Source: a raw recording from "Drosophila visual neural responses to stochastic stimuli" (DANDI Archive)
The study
The authors manipulate single cell types in the motion-detection circuit of the fly optic lobe and ask how the timing of excitatory and inhibitory inputs sets the speed tuning of the direction-selective T4 (light-edge) and T5 (dark-edge) cells. T4 is excited by Mi1 and Tm3 and inhibited by Mi4 and CT1.

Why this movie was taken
It is one of many recordings collected to compare T4/T5 activity across manipulated and control flies; it was not chosen for what it shows. A living female Drosophila melanogaster has Mi4 synapses blocked by tetanus toxin (T4T5_GC6f_Mi4_TNT). T4 and T5 express GCaMP6f, brighter when calcium rises; two-photon imaging, 930 nm excitation. Left: fluorescence, fixed contrast. Right: dF/F against each pixel's 25th percentile in this clip, black -51.8%, white +531.8%. The clip covers the first 780 of 12762 raw frames, averaged in fours: 195 frames, 0 to 59.69 s, about 0.31 s each, assuming 13 Hz (the series header says 3 Hz). Visual stimuli were used, but their type and timing here are not stored. Frames are smoothed by 1 px, enlarged 2x and apparently already motion-corrected, so black margins or jumps can be artefacts; stripes or uniform flicker are probably stray stimulus light. Scale not recorded; orientation may be rotated or mirrored.

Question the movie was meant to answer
Where and when, if at all, does T4/T5 calcium fluorescence change during this minute in a fly with Mi4 output blocked?

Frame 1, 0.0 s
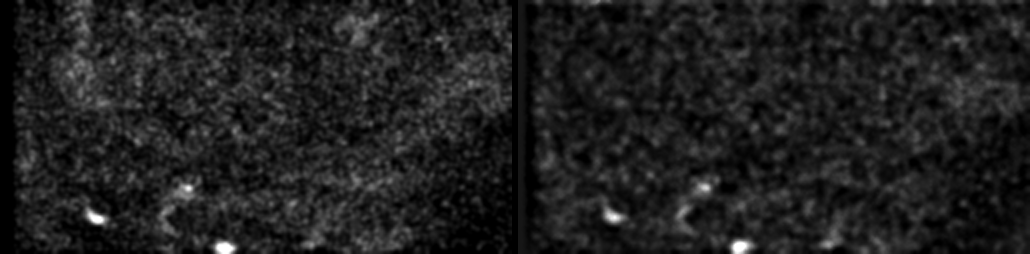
T4 and T5 are the fly's first strongly direction-selective neurons. From other work, T4 dendrites in the medulla compare light-edge signals from neighbouring points of the eye, T5 dendrites in the lobula do the same for dark edges, and both send axons into the four direction-tuned layers of the lobula plate. In T4, fast excitation from Mi1 and Tm3 meets inhibition from Mi4 and CT1; their relative timing helps set which direction and speed drive the cell. Here tetanus toxin cleaves synaptobrevin in Mi4, removing its vesicle release while leaving CT1 inhibition. T5 lacks that direct Mi4 input, but both types carry GCaMP6f, so brightness alone cannot separate them.

At the start, most of the labelled tissue is near resting calcium: its fluorescence is faint and diffuse, and dF/F, including in the close-up, is a low grain that looks mostly like photon noise. The exceptions are a few compact spots and a short curved process along one edge of the field, bright in both panels. Being above their own baseline, they may be neurites with raised calcium, but bright structures shifting position would look similar. Whether a stimulus is on is unknown, and one frame cannot show an effect of losing Mi4.

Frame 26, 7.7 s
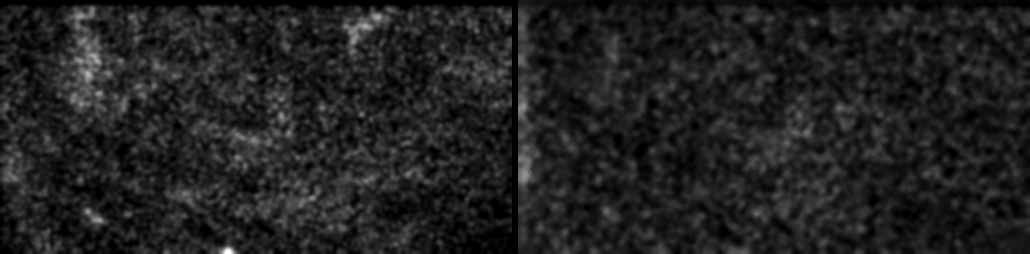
The labelled T4 and T5 neurites remain near resting calcium after a brief, widespread brightening at 0.3 s, which is stronger in labelled neuropil than in the dimmest tissue and so is not just stray light. The curved process fades by 1.2 s, while the two compact spots stay in place and fall toward their own baselines over about three seconds. A faint structure returns at the curved process's place at 4.0 s, just as the black margin shifts again and one compact spot sharpens. That makes movement of the brain through the focal plane the likelier cause of its appearance, although a brief calcium event ending is not excluded for the first second.

From about 3.7 s, a small branched patch of neurites looks sharper in fluorescence without a matching rise in dF/F, which suggests tissue settling in focus, not cells activating. Faint strands in the central neuropil come and go at noise level. The bright strip along one edge of the dF/F map probably reflects pixels whose baseline was lowered by the shifting margin. Without Mi4 release, T4/T5 show no obvious sustained rise here, but without stimulus timing or a control this says little about inhibition.

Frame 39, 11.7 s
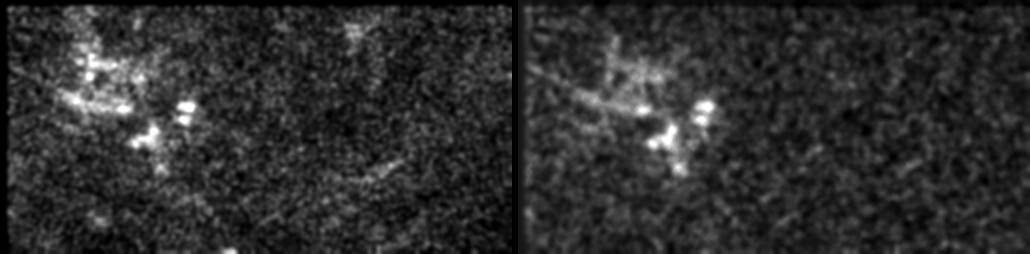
A local group of T4 and/or T5 neurites now shows the clearest probable calcium rise so far. A column of fine neurites near one side begins to rise at 11.1 s and is strong at 11.4 s; by 11.7 s thin processes and several bouton-like swellings beside it are bright in both fluorescence and dF/F, while the rest of the neuropil stays near baseline. The small branched patch and the spot at the field's edge hold their places, so sideways movement is unlikely; a focal shift is not excluded. Weaker activity came first: from 8.3 s an oblique band of neurites on the opposite side brightened modestly, ending in one bright short process at 10.5 s that had faded by 11.1 s.

From about 9 to 10 s, a background also rises by nearly the same amount in dim and bright tissue. That is not how calcium in labelled cells would look; it is probably stray light from a brightening stimulus screen. Because T4/T5 arbors map visual space, such local activation then probably means that a few columns received a suitable moving edge. Spontaneous activity is the less likely alternative. T4 and T5 evidently can still be activated, but these frames cannot tie the response to Mi4 loss.

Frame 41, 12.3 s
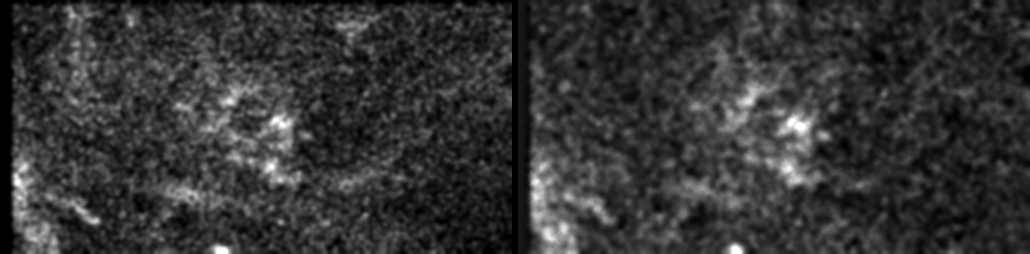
The calcium signal passes from one group of neurites to the next, as expected when a moving edge crosses neighbouring columns of the retinotopic map. The neurites active at 11.7 s dim by 12.0 s; their paired swellings are still recognisable, weaker, among newly brightened branches. By 12.3 s these have largely faded, and a further group has brightened on the far side. The small branched patch and a faint distant strand stay nearly in place, so tissue drift cannot explain this advance, although the fast fading could include some focal change.

The even background keeps climbing with the advance, which fits a light edge moving onto the screen. If so, the responding cells are mostly T4, the type that normally receives Mi4 inhibition, since T5 answers dark edges. Recordings from other flies of this dataset, including one labelled as a control, are active at this same time, which argues against a spontaneous wave. A second group near the field's edge, including an oblique process, also brightens in fluorescence, probably another part of the map or another layer. The compact edge spot's dF/F jump probably reflects its small shift. Responses remain brief and local without Mi4 release, but speed tuning cannot be judged.

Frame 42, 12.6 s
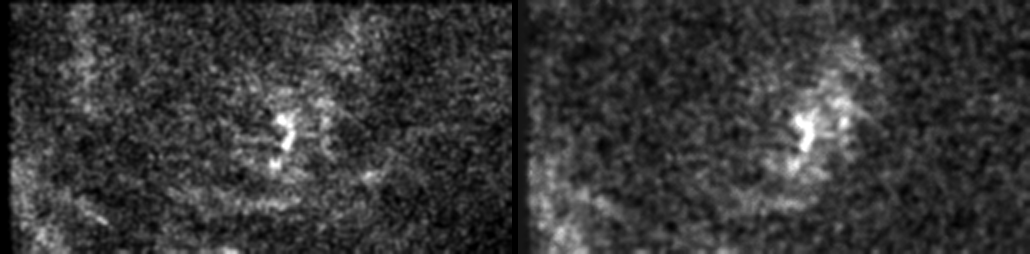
The calcium signal keeps advancing across the T4/T5 arbor in the same direction. The group that led at 12.3 s is now mostly back near baseline, while neurites beyond the active core brighten: a few bouton-like swellings, then a diffuse band reaching farther out, clearer in dF/F than in raw fluorescence. The core stays active, and its two adjoining swellings now appear as one strong, curved process. Calcium may be filling the neurite between them, but a small focal change could also reveal that link.

The compact edge spot and oblique process shift slightly and dim, so the tissue probably moved a little; that shift is too small to account for the newly active group, but makes the dimming near the edge ambiguous.

The continued sequence supports a stimulus crossing neighbouring columns, although a spontaneous wave remains possible. The persisting core could reflect continued input or slow calcium and GCaMP6f decay, so it is not evidence of prolonged excitation from Mi4 loss.

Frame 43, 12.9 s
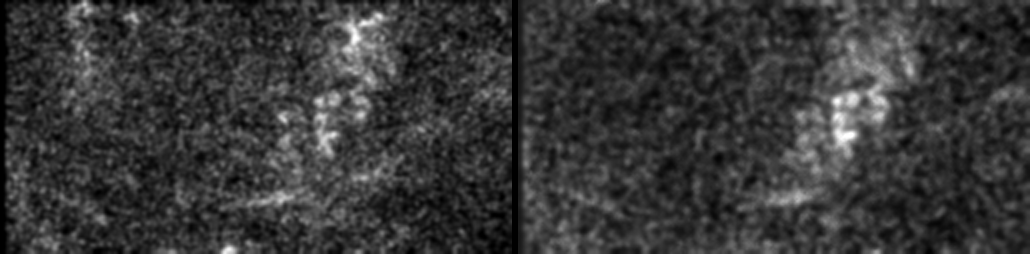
The calcium signal moves on again: the neurites just beyond the core, faint or only spotted with bright swellings at 12.6 s, now form the strongest group, a chain of bouton-like swellings with a second cluster beside it. The curved core process falls to weak dF/F within 0.3 s, so its earlier persistence is unlikely to have been prolonged excitation. Such a drop is fast even for GCaMP6f decay, and focal change may add to it.

The branched patch farther along the path, at the field's edge, now joins in. It is bright even at rest, yet its fluorescence more than doubles from its resting level and its dF/F averages about 155%, up from about 25% before the signal arrived. The response has therefore reached it, perhaps helped a little by focus. The margin also shifted slightly, but the compact edge spot stays visible, and sideways motion cannot turn one process into a differently shaped cluster.

The even background is now near its highest level, so the steady sequence fits a light edge crossing neighbouring columns and driving T4 in turn better than a spontaneous wave.

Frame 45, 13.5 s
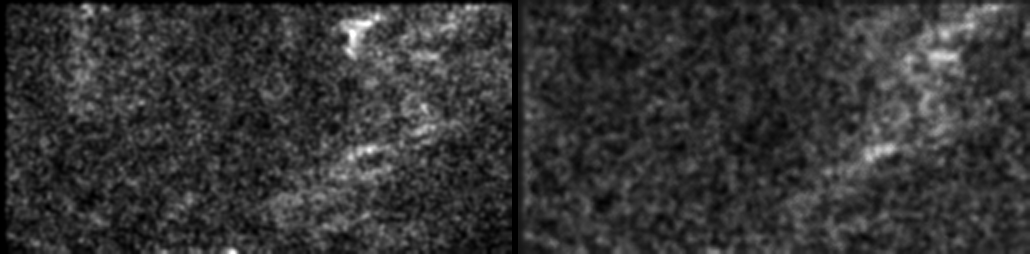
The T4 and/or T5 calcium signal moves on past the bouton chain, now weaker and more spread out. The chain, strongest at 12.9 s, has lost its distinct swellings by 13.2 s, leaving a diffuse band and one bright swelling ahead of it. That swelling fades by 13.5 s, when short processes farther on in the same direction form the leading edge. Nearer the oblique process, the signal also shifts forward onto a parallel strand, so the advance seems to cover a broad front, as a long edge sweeping many columns would produce.

The branched patch at the field's edge peaks at 13.2 s, with fluorescence more than three times its resting level and dF/F averaging about 206%, then falls to about 129% by 13.5 s. It takes its turn in the sequence, a real response on top of a high baseline. The compact edge spot holds its place, but changes in depth may contribute to the rapid replacement of shapes. Each group is active only briefly, so no prolonged excitation is evident without Mi4 release, though a control is needed.

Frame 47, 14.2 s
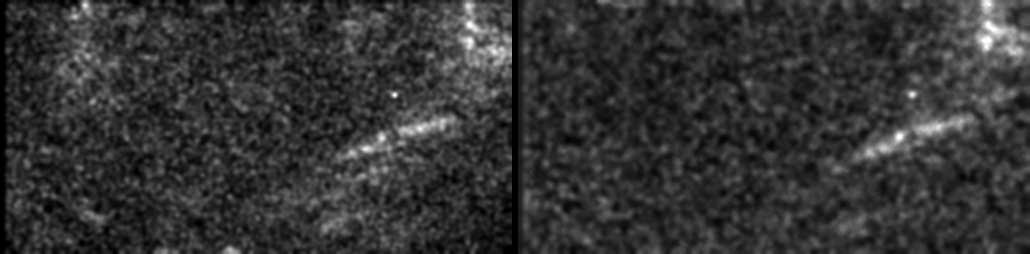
The labelled T4 and/or T5 neurites are now bright in two separate places, while the tissue between them returns to near baseline. By 13.8 s, the short bright stretch on the oblique strand has become one long, thin process, strong in both fluorescence and dF/F. At 14.2 s it is dimmer and beaded, its near end faded and its far end still bright. The other group reaches the field's corner, where a diffuse patch at 13.8 s becomes a compact cluster of swellings.

Both groups keep moving the same way: the bright part of the strand shifts steadily forward along it while the corner cluster forms level with its far end. The two are therefore probably parts of one broad front, reaching swellings in one part of the neuropil and a bundle of thin, parallel neurites, perhaps axons, in another. The branched patch falls back to its resting fluorescence by 14.2 s with the margin steady, as the front leaves it behind. A passing edge explains this best, and nothing here isolates an effect of losing Mi4 release.

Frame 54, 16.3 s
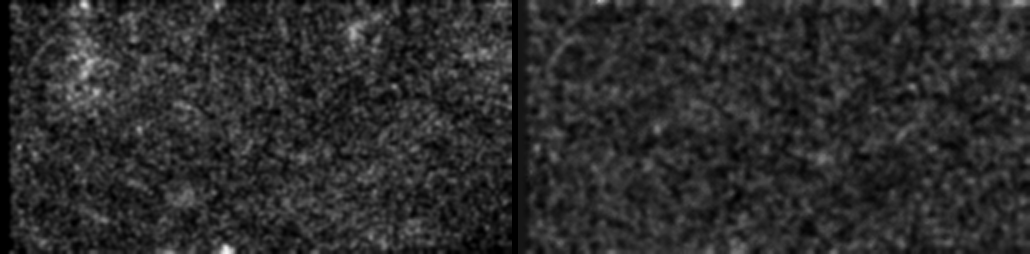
The T4 and/or T5 calcium episode draws to an end here, and most labelled neurites return to near baseline after about four seconds of activity. The oblique strand dims first: it is weaker at 14.5 s, while a short segment beyond its far end brightens, and by 14.8 s only faint fragments remain, farther toward the corner. The strand's signal thus keeps advancing until it fades. The corner cluster peaks at 14.2 to 14.5 s and drops sharply by 14.8 s, but then declines slowly, holding about a third of its peak until 16.0 s. That is longer than GCaMP6f decay alone should last, so weak continuing input or a focal change probably contributes.

Elsewhere, two patches of neurites near the field's edge sharpen in fluorescence with little matching dF/F, so focus or high baseline explains them better than new firing. The even background stays high after the signal has passed, as it would if a light edge had crossed and left the screen bright. Most of these probable T4 neurites fall silent under that steady light without Mi4 release, but whether they do so at normal speed is unknown.

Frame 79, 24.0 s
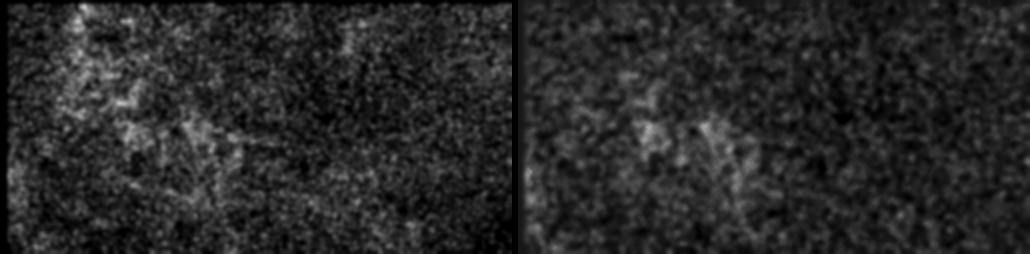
Most T4 and/or T5 neurites stay near baseline for more than six seconds, then a second episode begins at about 23.4 s, in the same column of neurites where the first sweep began. By 23.7 s swellings beyond it are active, and by 24.0 s two neighbouring patches with fine branches, farther on, have risen together in fluorescence and dF/F while the starting column dims. The signal is again moving toward the quiet far half.

The even background falls from about 21.5 s, so the screen is probably darkening. This sweep is then likely a dark edge, which would drive T5, the type without direct Mi4 input. Other flies of this dataset, including the control, also respond near 23 to 24 s, which argues against spontaneous activity.

The compact edge spot is dim at 24.0 s, so the tissue may have moved, and focus may contribute. During the lull, the corner where the first sweep ended stays weakly raised for several seconds, and a short process there is bright at 18.2 s, while the margin is starting to shift; focus may explain the process, less easily the long glow. Elsewhere, the quiet argues against continuous T4/T5 firing without Mi4 release.

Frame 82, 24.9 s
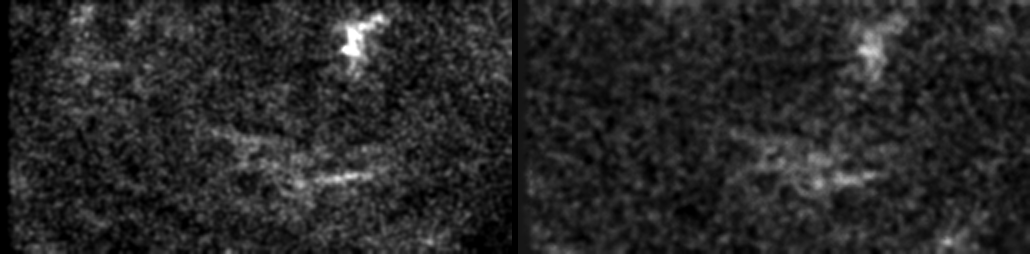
The second T4 and/or T5 episode continues in the same direction: the calcium signal moves from the two patches active at 24.0 s toward the half of the neuropil that had been quiet. By 24.3 s the rear patch has faded and a compact cluster of bouton-like swellings beyond it peaks in both fluorescence and dF/F. At 24.6 s it falls to a short process and one swelling, while faint neurites rise farther ahead, and at 24.9 s these become a diffuse band with a thin, straight process at its front. With the background still falling, a dark edge crossing neighbouring columns and driving mainly T5 would produce this order.

The branched patch near one edge, faint but in place since 24.0 s, flares within 0.3 s: its fluorescence doubles and its dF/F averages about 170%, up from 46%. It is clearly active, from a high baseline, as the front reaches its level.

The cluster's drop by 24.6 s is fast for GCaMP6f, so focal change may add to it. Brief, successive activation persists without Mi4 release, but speed tuning remains untested.

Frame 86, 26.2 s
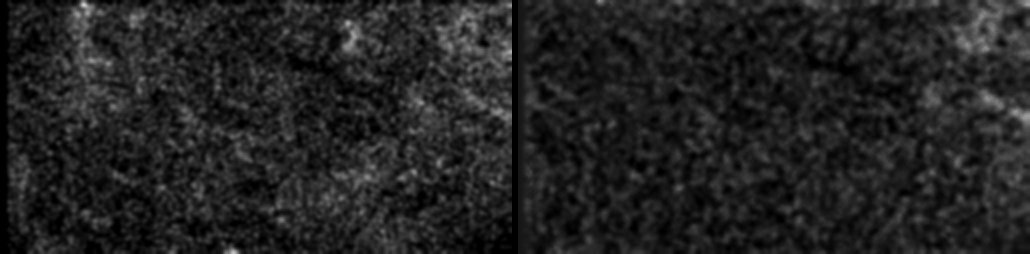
The T4 and/or T5 calcium signal crosses the remaining neuropil and fades near the far edge, so this second episode, like the first, is a brief sequence of local activations. The rear of the diffuse band dims by 25.2 s, leaving the thin process and fainter strands ahead of it. By 25.5 s two short parallel processes dominate, and at 25.8 s only a weak oblique strand extends farther on. Meanwhile, neurites near the field's corner rise from 25.2 s, form a cluster of swellings at 25.8 s and weaken by 26.2 s, when a short process at the adjacent edge is also raised.

The branched patch stays strong at 25.2 s, roughly halves in dF/F by 25.5 s and is back at rest by 26.2 s, a decay of about a second that GCaMP6f alone can explain. It remains visible in fluorescence at rest, so it has a high baseline.

The background finishes its fall as the signal leaves, as a dark edge that has crossed the whole screen would leave it, so T5 is the likelier responder. Activity ends promptly; because T5 lacks direct Mi4 input, that says little about Mi4 loss.

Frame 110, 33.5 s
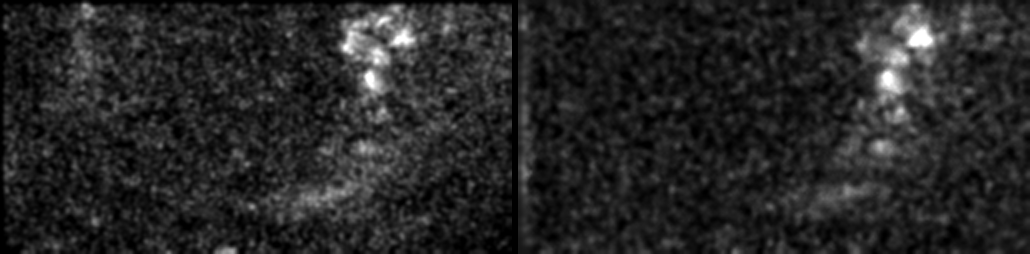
The T4 and/or T5 neurites stay near baseline for about six seconds, then a third episode begins at 32.6 to 32.9 s, at the side where both earlier sweeps ended. Neurites in that corner and a set of long, parallel oblique strands brighten together at 32.9 s; by 33.2 s the strands are strong and many swellings have appeared beside them. By 33.5 s a line of bouton-like swellings farther in, ending in a weaker diffuse band, carries the signal. The advance is therefore already visible, and it runs opposite to the first two. The compact edge spot keeps its place, so sideways movement cannot explain this. The branched patch beside the strongest swellings rises sharply, with dF/F averaging about 150%.

The even background climbs again from about 32.5 s, so a light edge probably enters from the opposite side and drives mainly T4. The reversed order shortens the gap since the last onset to about 9 s, against 12 s before, so onsets alone are not strictly periodic. A reversed sweep tied to a screen change fits visual stimulation much better than spontaneous waves. Without Mi4 release, these neurites still rest quietly between episodes, but a control is needed to judge response size.

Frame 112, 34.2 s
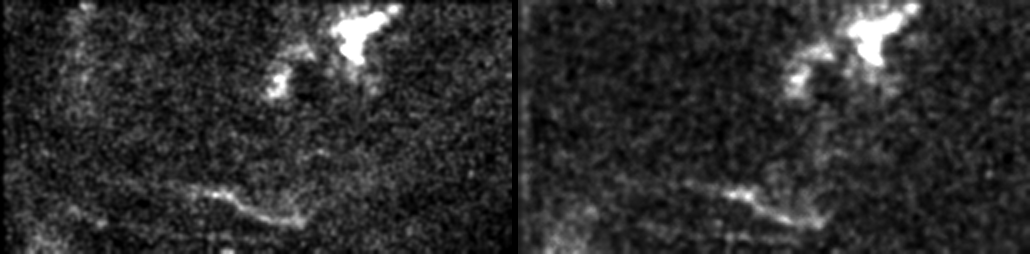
The T4 and/or T5 calcium signal carries the third episode onward into the half of the neuropil that was quiet, opposite to the first two sweeps. By 33.8 s most of the line of swellings has faded, and its diffuse band is replaced by short segments ahead. By 34.2 s a separate group of swellings and a long, thin, curved process have risen beyond it in both fluorescence and dF/F, and the far corner begins to glow. The compact edge spot barely moves, so sideways drift cannot explain this. With the background still rising, a light edge crossing successive columns in the reverse direction fits best.

The branched patch is now the strongest response: it becomes very bright by 33.8 s and stays so at 34.2 s, with much of it at the top of the dF/F scale. Its rise is larger than in either earlier sweep, so its neurites may prefer this direction, although focus may contribute. Continued input or slow calcium decay could sustain it for these two frames; without a control, neither points to Mi4 loss.

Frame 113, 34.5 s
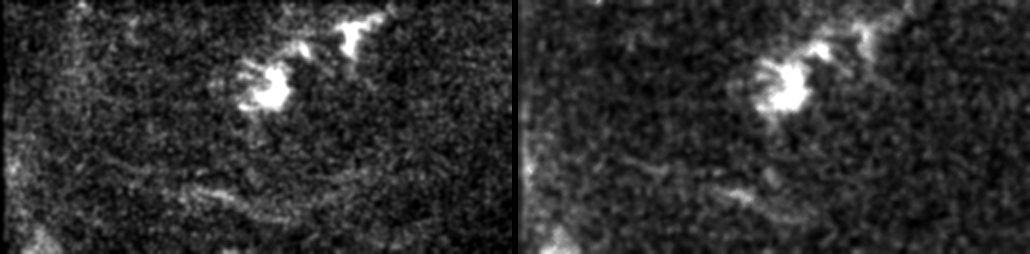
The T4 and/or T5 calcium peak passes from the branched patch to the group of swellings ahead of it, continuing the third episode in the same direction. Within 0.3 s that group becomes the strongest response, a compact mass with several fine branches on its leading side, bright in both fluorescence and dF/F. The branched patch falls from near the top of the dF/F scale to a little under half of that level, about the loss that GCaMP6f decay allows in one frame, and stays bright in fluorescence because of its high baseline. Both keep their places, so sideways drift cannot explain the handover, though a focal change may sharpen it.

The long curved process also dims, most at its trailing end, while a faint strand ahead of it and a cluster in the far corner brighten. A moving edge reaching successive columns would produce this order. The patch's fast fall argues against the prolonged input I allowed at 34.2 s, so prolonged firing without Mi4 release is still not evident.

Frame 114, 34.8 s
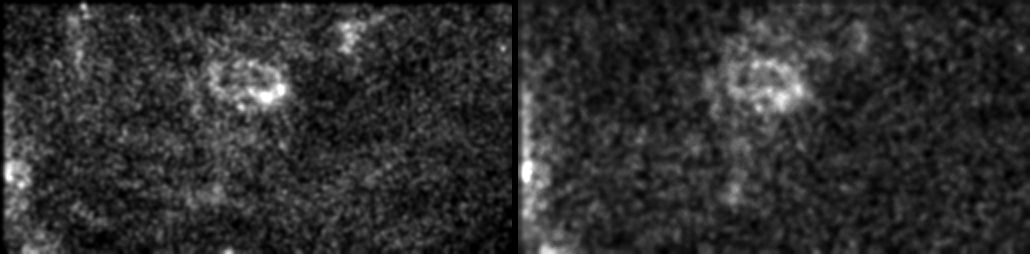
The T4 and/or T5 group that peaked at 34.5 s is already losing its calcium signal, while weaker activity spreads to its leading side. Within 0.3 s its compact mass falls to a loose ring of small swellings around a dimmer centre, strongest at the trailing lower corner and reaching slightly farther forward than before. The ring may be separate terminals or branches that the bright mass had merged, but a small change in depth could also reveal this shape. Taken over the whole group, only about a third of the signal is lost, well within GCaMP6f decay.

The long curved process disappears, leaving a faint patch near its former leading part, and the branched patch keeps only about a quarter of its rise while staying visible in fluorescence. Ahead, neurites at the far edge brighten in both measures as the corner cluster dims, though the lowered baseline there may exaggerate dF/F. The sequence still fits a passing edge. The losses in the curved process and patch are fast for GCaMP6f, so focal movement may contribute there, and the decay cannot be used to judge loss of Mi4 release.

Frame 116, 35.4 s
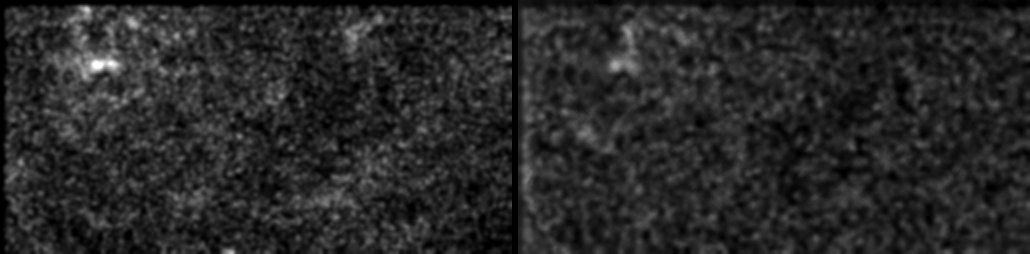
The third episode is nearly over: most T4 and/or T5 neurites are back near baseline, and the remaining calcium signal has moved on toward the far corner. By 35.1 s the ring of swellings has shrunk to a weak arc at its trailing corner, while a short curved process and thin, faint strands appear ahead of it. By 35.4 s these have faded too, and two adjoining swellings with a short process beside them stand out farther on. The swellings are bright in fluorescence but only modest in dF/F, so a small calcium rise on a high baseline, or a focal change, is likely.

The far-edge neurites also fall to baseline within 0.6 s. The compact edge spot stays in place, so sideways drift does not explain these losses, though movement in depth may speed them. An edge leaving this part of the map, or a spontaneous wave, would end this way. As in the earlier episodes, no prolonged activity is visible without Mi4 release.

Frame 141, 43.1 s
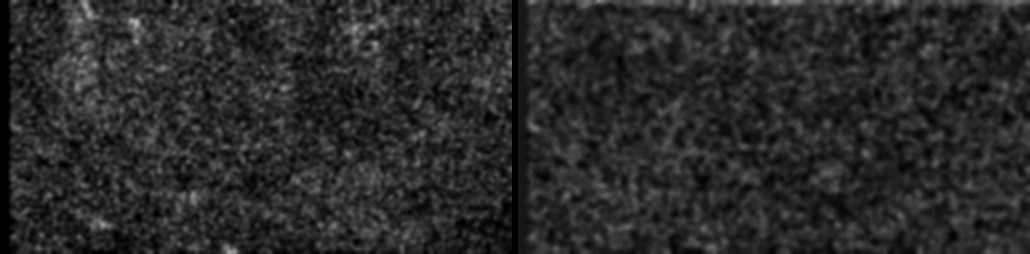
The T4 and/or T5 neurites finish the third episode and then rest for most of this interval. The last group, the column of neurites where the first two sweeps began, peaks at 35.7 s, when several more swellings and a short branch join the two seen before; all have faded by 36.0 s, and dF/F there stays at noise level through 43.1 s. The third sweep has thus crossed the whole neuropil in about three seconds, in reverse. A diffuse glow around that column remains in fluorescence, as expected from baseline GCaMP6f rather than continuing activity. The even background stays high, as after a light edge that leaves the screen bright.

One exception is a thin oblique process at the opposite edge of the neuropil, raised from 36.6 to 37.8 s and nearly gone by 39.4 s. The margin shifts most over the same second, and a compact spot sharpens too, so movement into focus is the likelier cause; a small separate calcium event is possible. The small branched patch sharpens at 37.8 s with little rise in dF/F.

Low resting activity again persists under steady light without Mi4 release.

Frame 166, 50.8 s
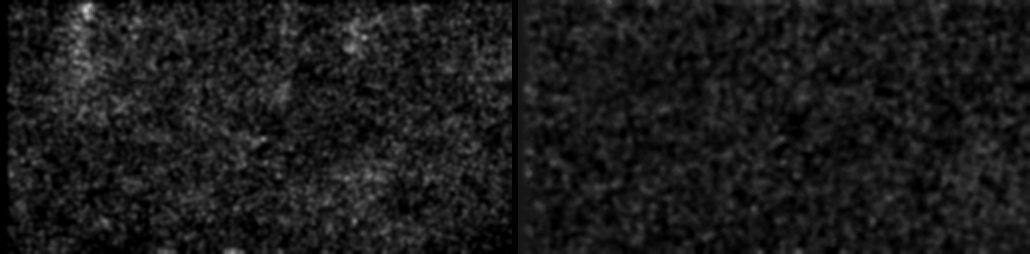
The T4 and/or T5 neurites run through a fourth episode, which crosses the neuropil in about three seconds in the same direction as the third, then they rest. It begins at 44.6 to 44.9 s as a strong spot in the corner where the third also began. At 45.5 s a bent process joins the branched patch to a bright swelling at the field's edge, and at 45.8 s the patch itself peaks, with dF/F averaging about 209%. A short oblique process farther on lights at 46.2 s, and a stretch ahead of it at 46.5 s. Faint strands follow by 47.1 s, and at 47.4 to 47.7 s the column of neurites at the far side brightens with a thin process below it. By 48.3 s nearly all have returned to baseline.

The even background falls from about 46 to 49 s, so a dark edge, moving the way the previous light edge did, probably drives mainly T5. Activity in the other flies, including the control, falls at 45 to 48 s too. The responses are weaker and sparser than in the third episode, but T5 lacks direct Mi4 input and the imaged cells may differ, so this is not evidence about Mi4. From 48.3 s dF/F stays near noise level.

